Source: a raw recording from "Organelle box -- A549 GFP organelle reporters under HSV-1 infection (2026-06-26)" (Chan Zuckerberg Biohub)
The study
Live A549 human lung adenocarcinoma cells, each well carrying one GFP-tagged organelle marker, are left uninfected or infected with mCherry-tagged herpes simplex virus 1 (HSV-1) at MOI 3 and imaged by spinning-disk confocal.

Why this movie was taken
It is one field of many in a survey of organelle reporters, not chosen for what it shows. With this marker there are 32 infected fields (wells B1, C1) and 9 uninfected fields (well A1); fields of one well may overlap. This is an infected field, well C1. Top left: GFP-tagged NPM1, a nucleolus marker, as a maximum projection that may not span the cells' whole depth. Top right: label-free phase, one plane. Bottom left: the virus's mCherry, which fills infected cells, one plane. Bottom right: Hoechst (DNA), one plane. Seven frames, at 0, 3, 6, 9, 12, 15 and 18 h after virus was added; 0.352 µm per pixel. Cells can move, divide or detach unseen between frames. Contrast is fixed, fluorescence is shown with gamma 0.7 and the brightest parts can saturate. Bleaching, drift and focus are not corrected.

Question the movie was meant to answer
Do the NPM1 signal, DNA stain, cell shape and viral mCherry change over 18 h after virus is added, and if so when and in which cells?

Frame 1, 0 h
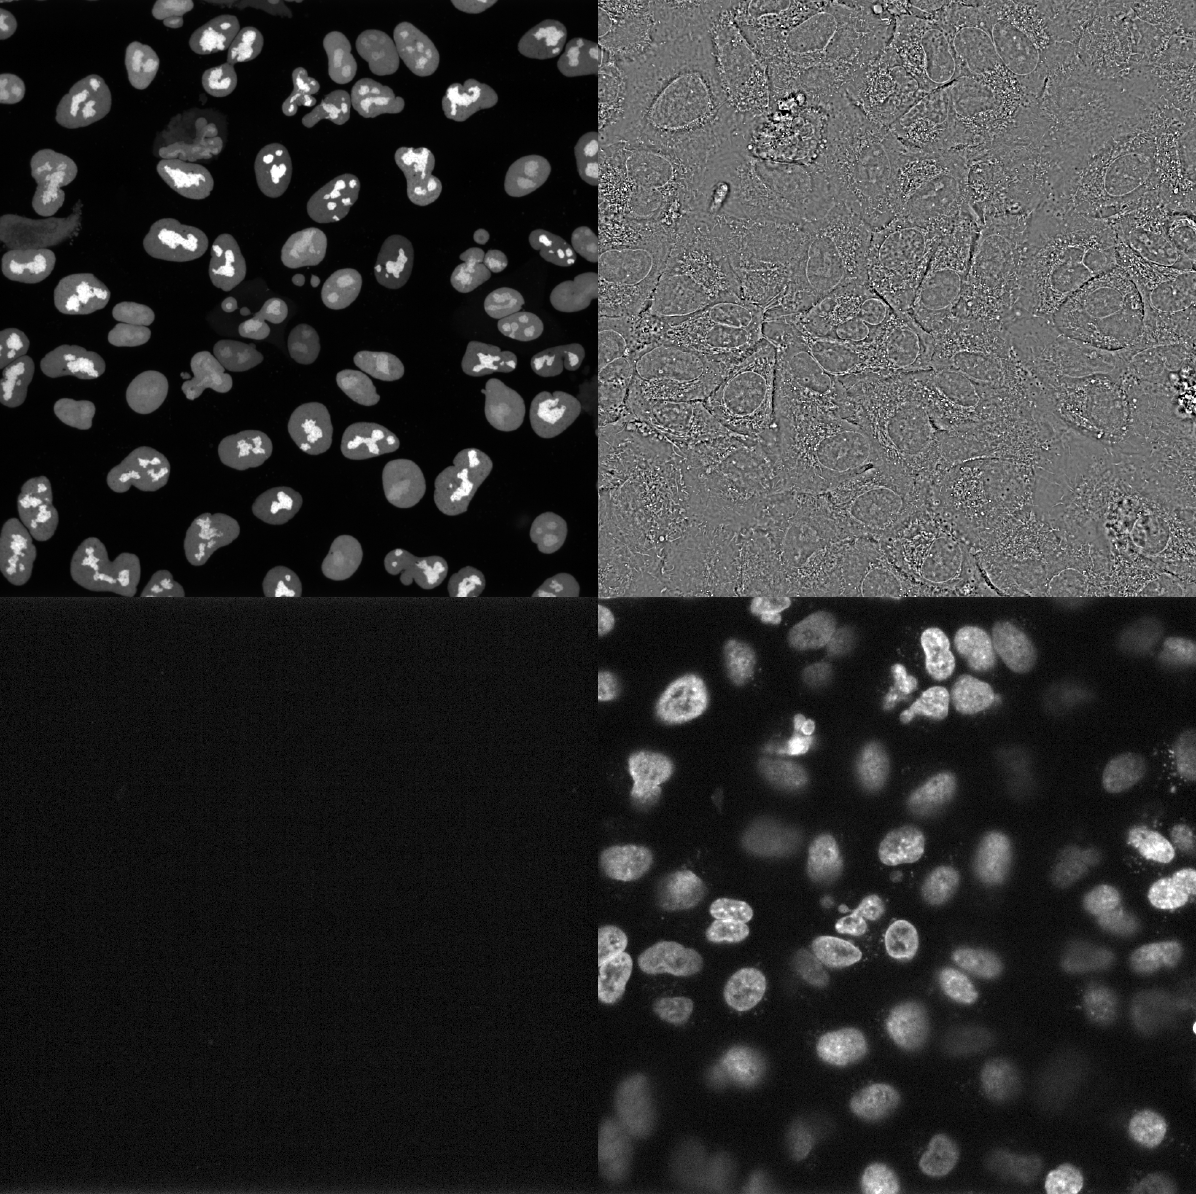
These A549 cells form a flat epithelial sheet in which most nuclei are running ribosome production. NPM1 concentrates in the granular outer part of the nucleolus, where it helps assemble ribosomal subunits and chaperone histones, and it exchanges constantly with a nucleoplasmic pool. Both pools are visible here: many nuclei hold bright, lobed or multiple nucleoli in a dimmer nucleoplasm. Others show only faint nucleoli or nearly even NPM1, so cells already differ before any viral effect, probably through reporter level or nucleolar state.

HSV-1 delivers its DNA through nuclear pores, then transcribes and replicates it in the nucleus. In other work, growing viral replication compartments push chromatin aside, and nucleolar proteins including NPM1 redistribute. The experiment asks whether that happens here, and in which cells.

At 0 h no cell shows viral mCherry above background, as expected before viral genes have had time to be expressed; this says nothing about how many particles have bound. Hoechst shows textured interphase chromatin, its uneven brightness partly reflecting nuclei outside the single plane. The cells remain spread and in contact. Several nuclei are lobed or accompanied by micronucleus-like bodies, and a granular, blebbed cell with condensed DNA appears to be dying. These abnormalities predate infection's effects and must not later be credited to the virus.

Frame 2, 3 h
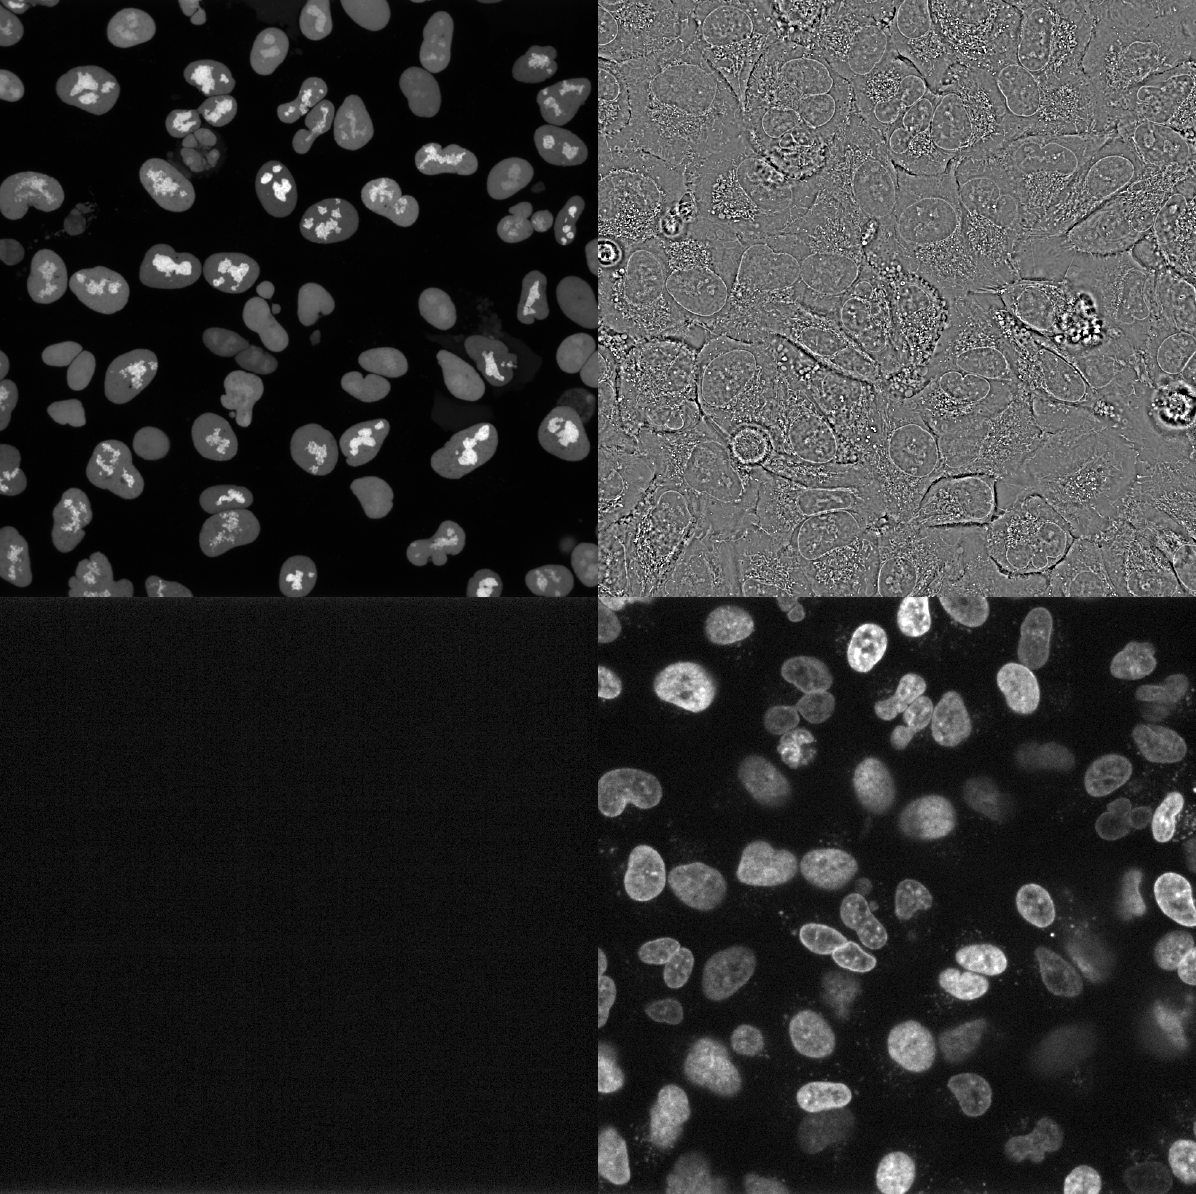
The cells remain at a stage where any infection is still hidden from the reporter: viral mCherry is at background in every cell 3 h after virus was added. In other work HSV-1 ICP4 already marks nuclear foci at 2 h (PMC6832731), so a dark reporter does not mean uninfected cells; its protein has probably not yet accumulated.

Nucleoli, however, are already changing. NPM1 still fills lobed nucleoli in many nuclei, but the nucleolar share of nuclear NPM1 falls from about 24% to 15%, and nuclei with clear nucleoli from about 87% to 63%. Nucleoli dim in most nuclei that can be followed, and their nucleoplasm does not brighten. Other infected fields show the same early fall while uninfected fields do not, so bleaching or focus alone is unlikely. NPM1 loss from nucleoli therefore probably begins before detectable reporter, though the uninfected cells are sparser and the inoculation itself could contribute.

The sheet stays spread as cells shift position. The dying cell's nucleus now appears broken into rounded pieces of NPM1 and clumped DNA, consistent with continuing apoptosis. A few other cells have rounded up, without clear mitotic chromosomes. Hoechst shows sharper nuclear rims and chromatin texture, probably because the nuclei lie closer to the focal plane, not because virus has pushed chromatin aside.

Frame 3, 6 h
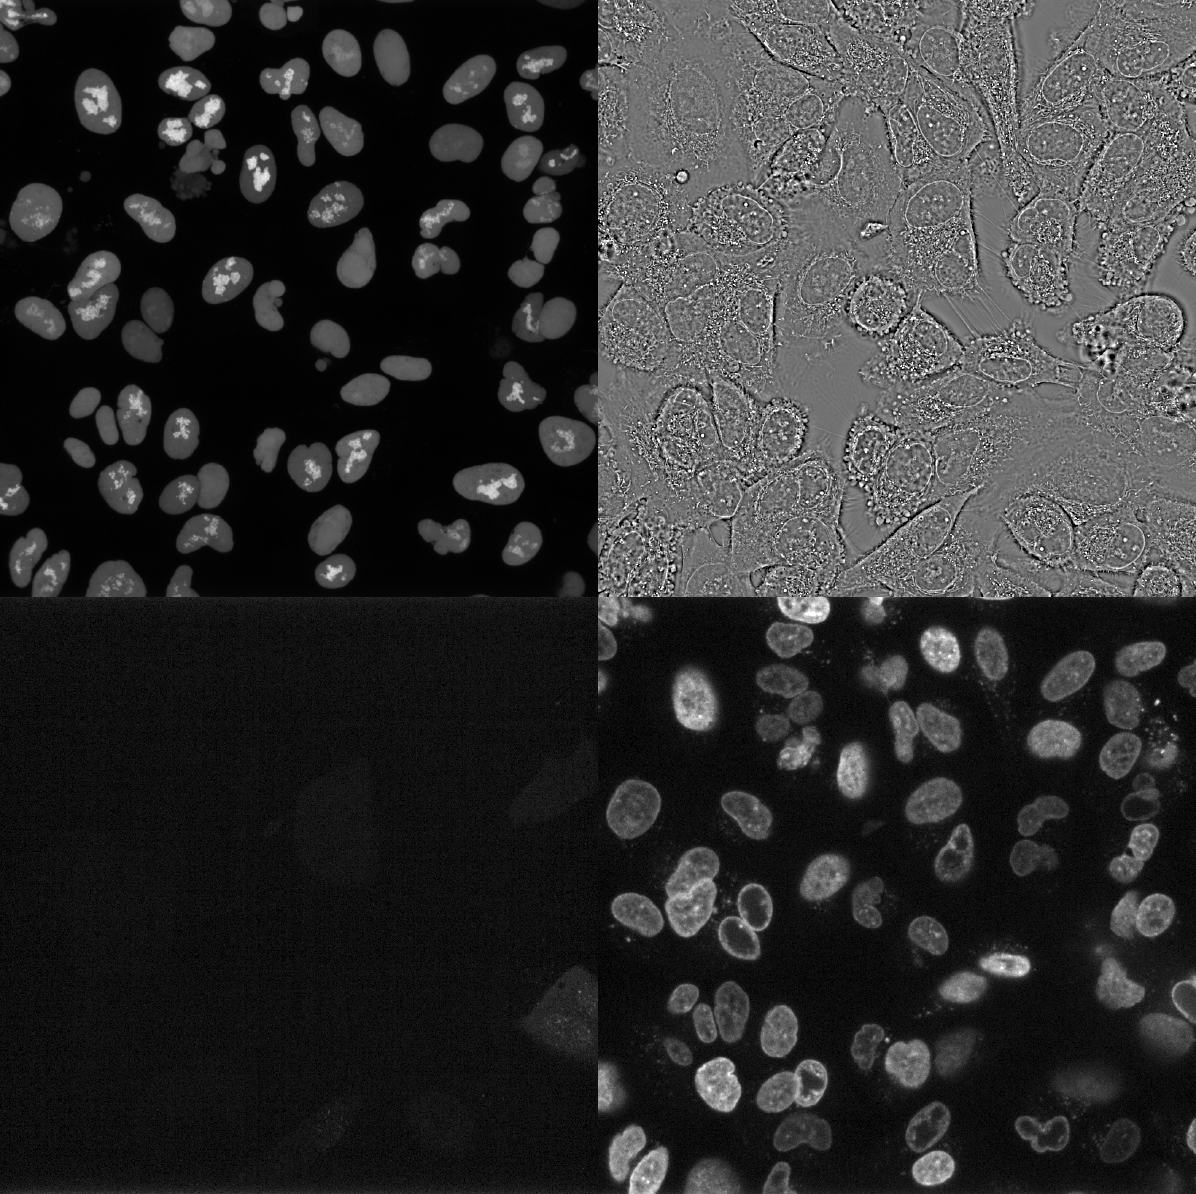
Infection is now becoming visible in individual cells. Viral mCherry rises above background around roughly one nucleus in ten, most strongly in a cell beside the right edge, so viral gene expression has reached detectable reporter levels there.

Several nuclei have also reorganised their DNA: Hoechst marks a thin rim around a dark interior, most clearly in a touching pair that probably still had textured chromatin at 3 h. Expanding viral replication compartments probably pushed host chromatin outward, as the two occur together in other work (PMC6832731); neighbours in the same plane stay textured, which argues against focus alone. The pair lies in a very faint mCherry patch, and the other strongly hollow nuclei also lie in faintly positive cells, so rims and first reporter appear within the same interval.

Nucleolar loss can now be tied to infection in single cells. A lobed nucleus with textured DNA and clear nucleoli at 3 h has a DNA rim, faint mCherry and only a small nucleolar remnant. The large nucleus in the brightest mCherry cell has lost most of its nucleolar NPM1 too. Many other cells keep bright, lobed nucleoli, and some were even from the start.

Some cells have pulled in their edges, opening gaps crossed by probable retraction fibres; this suggests weakened adhesion, and uninfected fields do not open such gaps.

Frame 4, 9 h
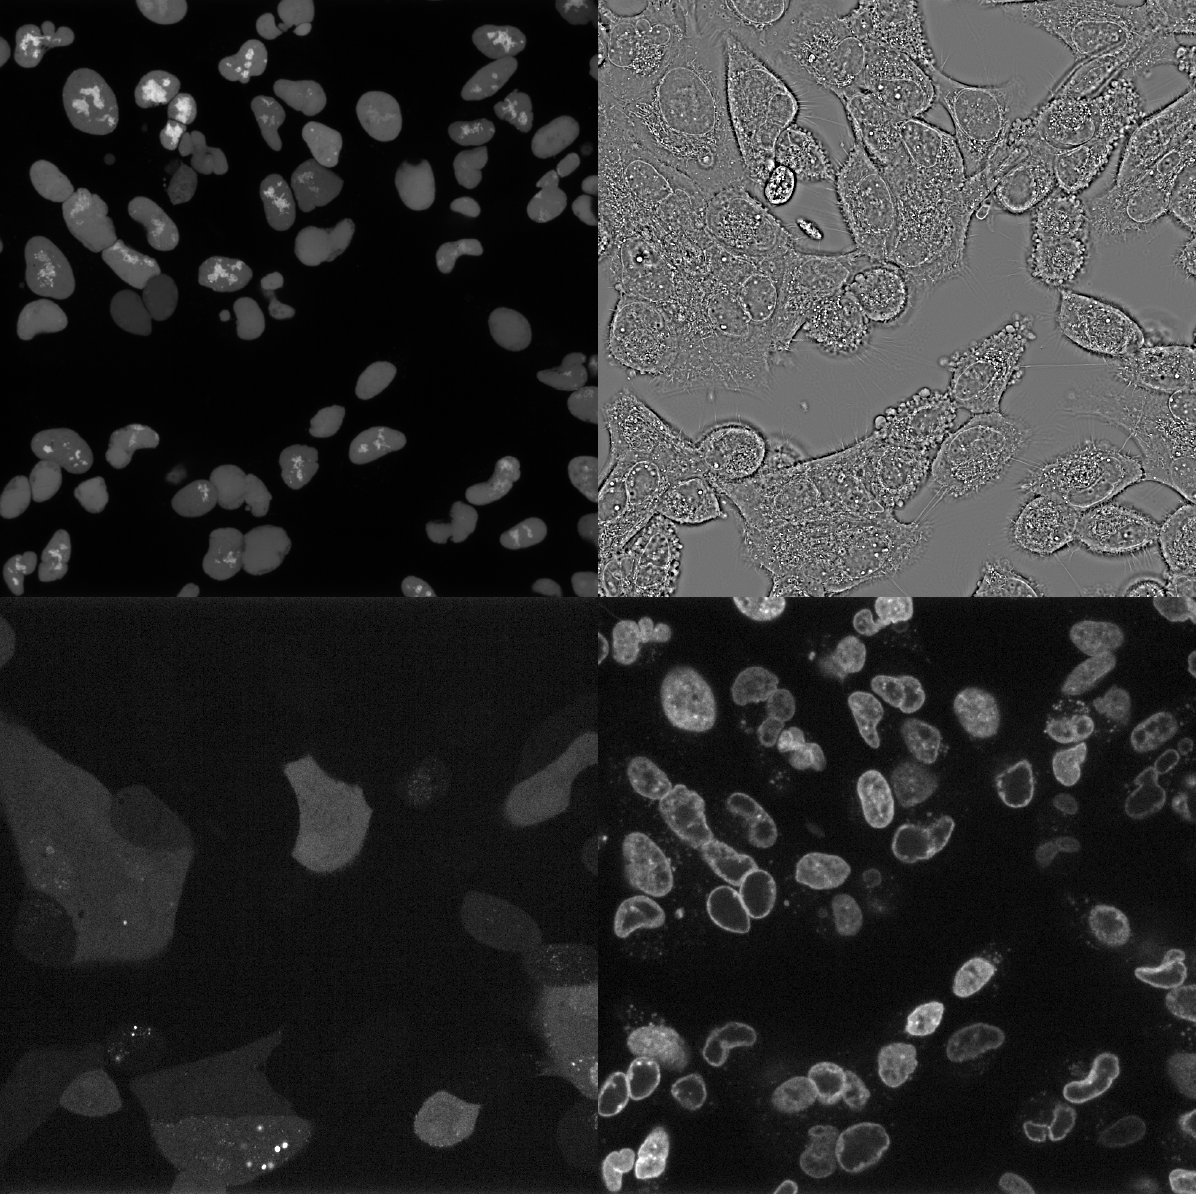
Infection has moved into productive expression in a subset of cells: viral mCherry now surrounds nearly half the nuclei, at very different levels, probably because viral programmes started at different times.

In several of the clearest mCherry-positive cells, chromatin forms a thin rim around a dark interior and NPM1 is nearly even. The lobed nucleus that had a rim and a small nucleolar remnant at 6 h completes this sequence: its NPM1 is now even while its mCherry has risen steeply. Expanding replication compartments probably displace the DNA, while NPM1 leaves nucleoli as ribosome assembly is disturbed; in other work the viral protein UL24 drives NPM1 (B23) redistribution (PMC10535440). Cells without detectable mCherry include several with textured DNA and strong nucleoli. Some rimmed nuclei with weak or no reporter still keep nucleolar NPM1, so chromatin can apparently move before the nucleolus has emptied.

The earlier hollow pair now lies within a broad mCherry-positive area whose signal is even around at least five nuclei with no internal boundary, so these cells have probably already fused into a syncytium. A dimmer cell at its edge keeps its own mCherry level and nucleoli.

Wider gaps and more rounded or blebbing cells show the sheet losing cohesion, probably through virus-driven cytoskeletal and adhesion changes.

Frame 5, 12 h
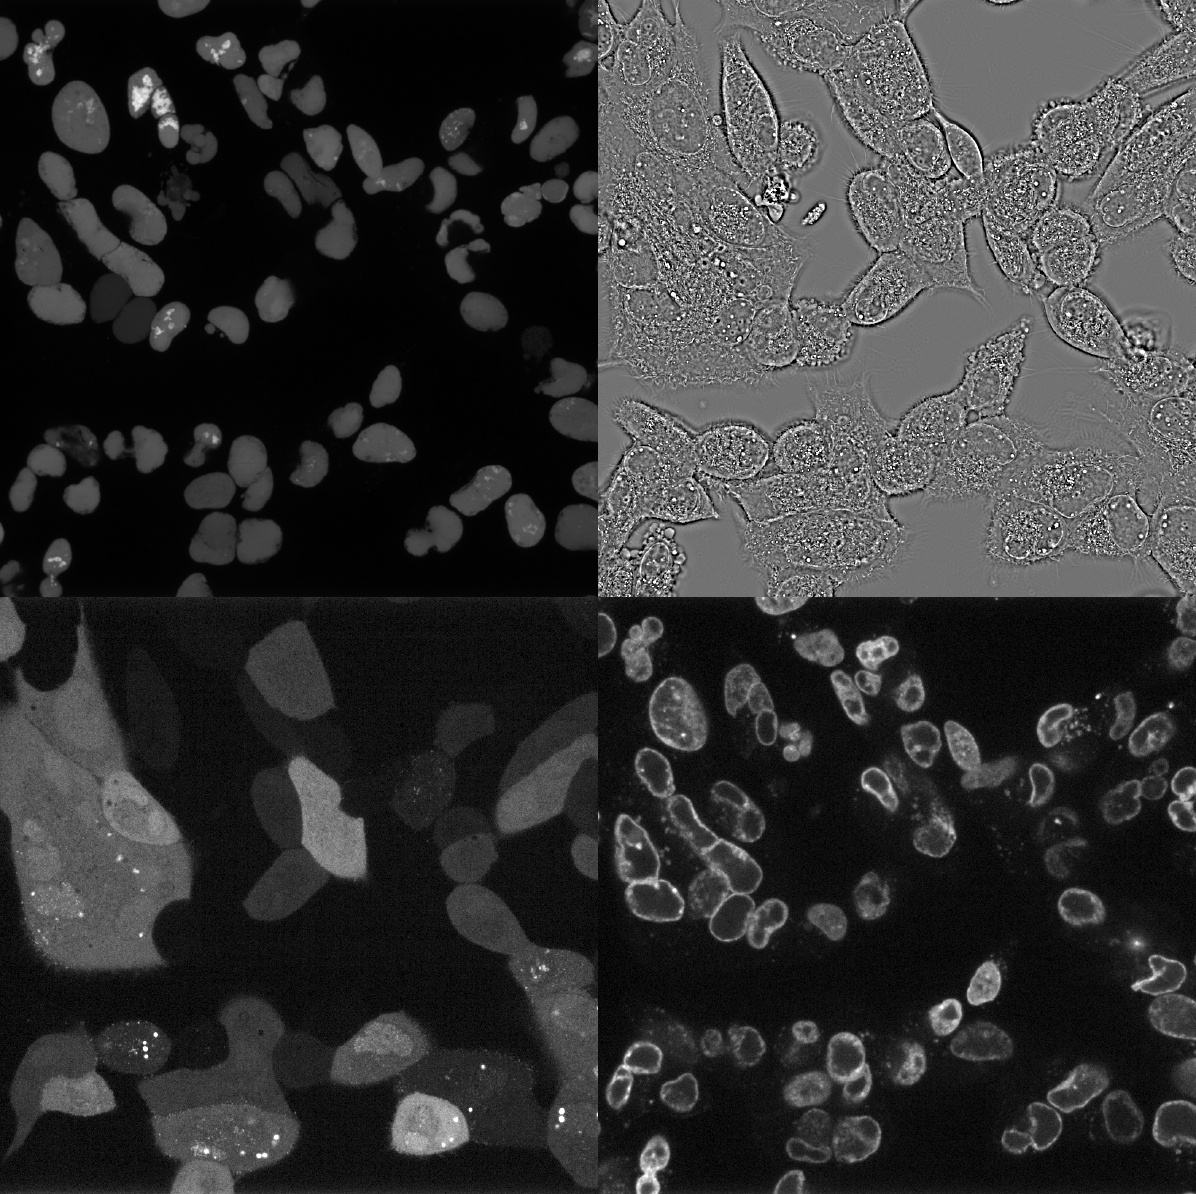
Infection has become general, with mCherry around more than four fifths of nuclei, and nucleolar breakdown spreads to cells that were reporter-negative 3 h ago. At 9 h the large nucleus near the upper-left edge had lobed NPM1 nucleoli, textured DNA and no detectable mCherry. By 12 h its NPM1 is nearly even, its chromatin has a sharp rim, and mCherry fills its cell. Its total NPM1 falls by only about 7% while the nucleolar share drops from 19% to 1%, so here NPM1 mostly redistributes within the nucleus rather than being destroyed, probably as replication compartments and viral proteins disrupt nucleolar assembly. Neighbours in the adjoining chain lose their remaining nucleoli too as their DNA hollows further. Focus is an unlikely explanation, since the spindle-shaped cell nearby, with only trace mCherry, keeps brilliant nucleoli.

That large nucleus's cell may have received viral protein by fusion as well as making it: its mCherry has jumped from background to nearly the level of the syncytium below, with only a thin darker line still between them. One cell at the syncytium's edge stands out sharply brighter, so it overlaps or abuts without sharing cytoplasm.

Reporter has risen in already positive cells, and some nuclei are now brighter than their cytoplasm. More cells are rounded, and some NPM1 nuclei are crescent-shaped or perforated by voids, perhaps indicating severe deformation or death.

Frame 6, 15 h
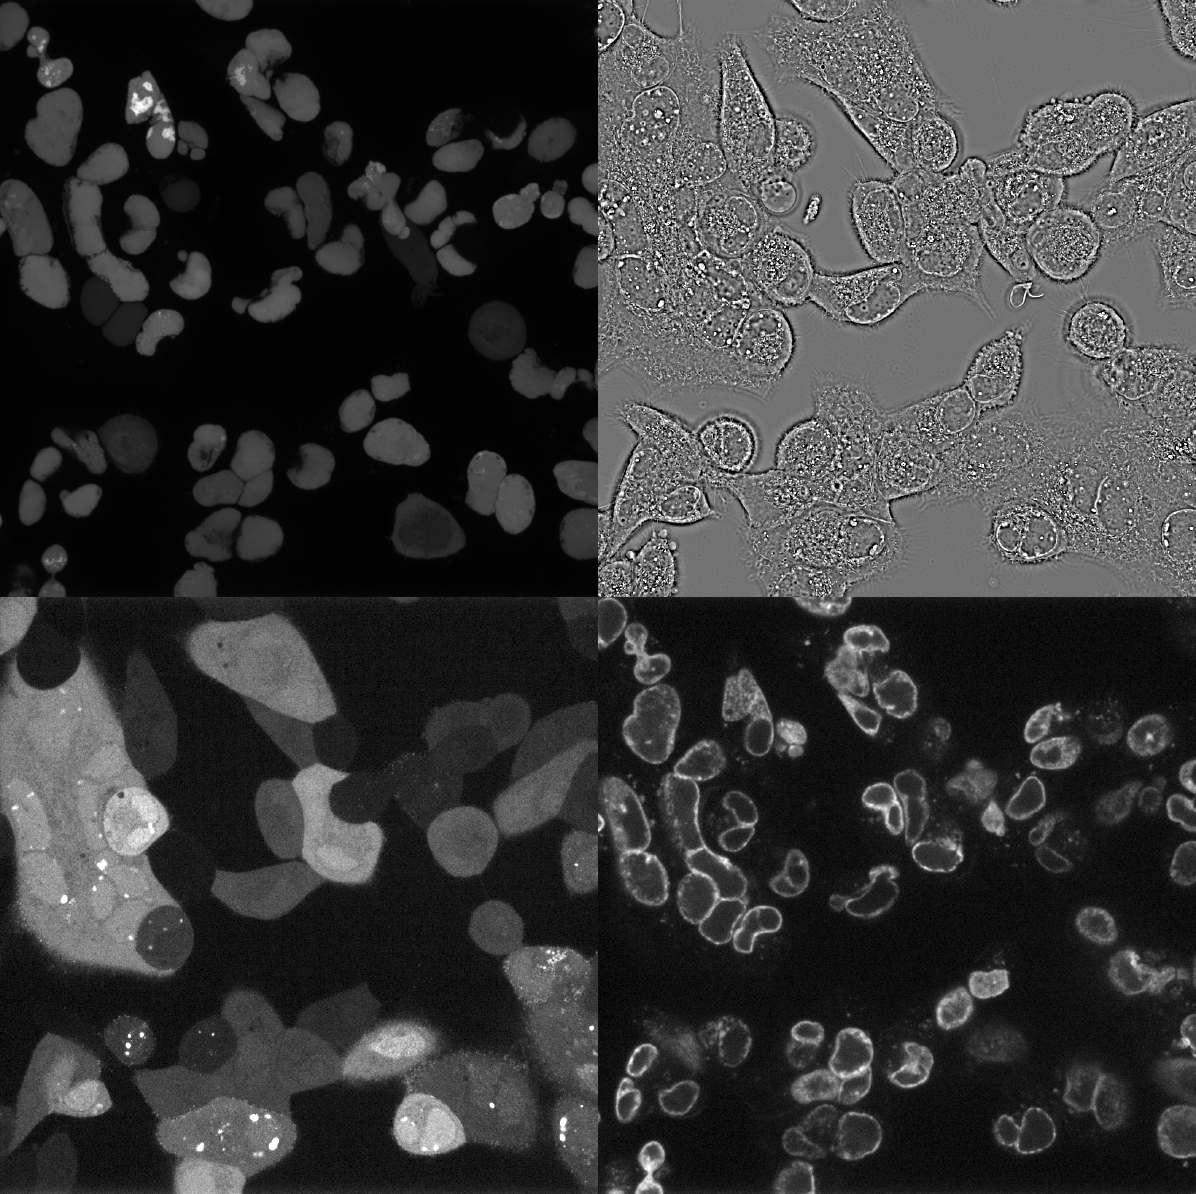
The infection is now dismantling cell boundaries as well as nuclei. The thin line that still separated the upper cell from the syncytium at 12 h, when mCherry on its two sides already nearly matched, is gone. Even mCherry now surrounds an arc of hollow, rimmed nuclei, so this cell has probably merged completely, through viral glycoproteins on one cell's surface fusing it with its neighbours. NPM1 has not mixed in the same way: the hollow pair stays three to four times dimmer than adjoining nuclei, so each nucleus apparently keeps its own NPM1 despite shared cytoplasm. The sharply brighter cell and a dim rounded one at the edge keep their own mCherry levels, so they are overlapping or abutting, not fused.

NPM1 now spreads beyond the nucleus in at least three infected cells, two of them rounded, filling nearly the whole cell while Hoechst still marks a nucleus. Mitosis is therefore unlikely; the nuclear envelope has probably become leaky, or import has failed.

Elsewhere, residual nucleoli continue to fade and rimmed nuclei bend into kidney and crescent shapes. The weakly mCherry-positive spindle-shaped cell still keeps bright nucleoli, though one of its nuclei is hollow, consistent with a delayed infection.

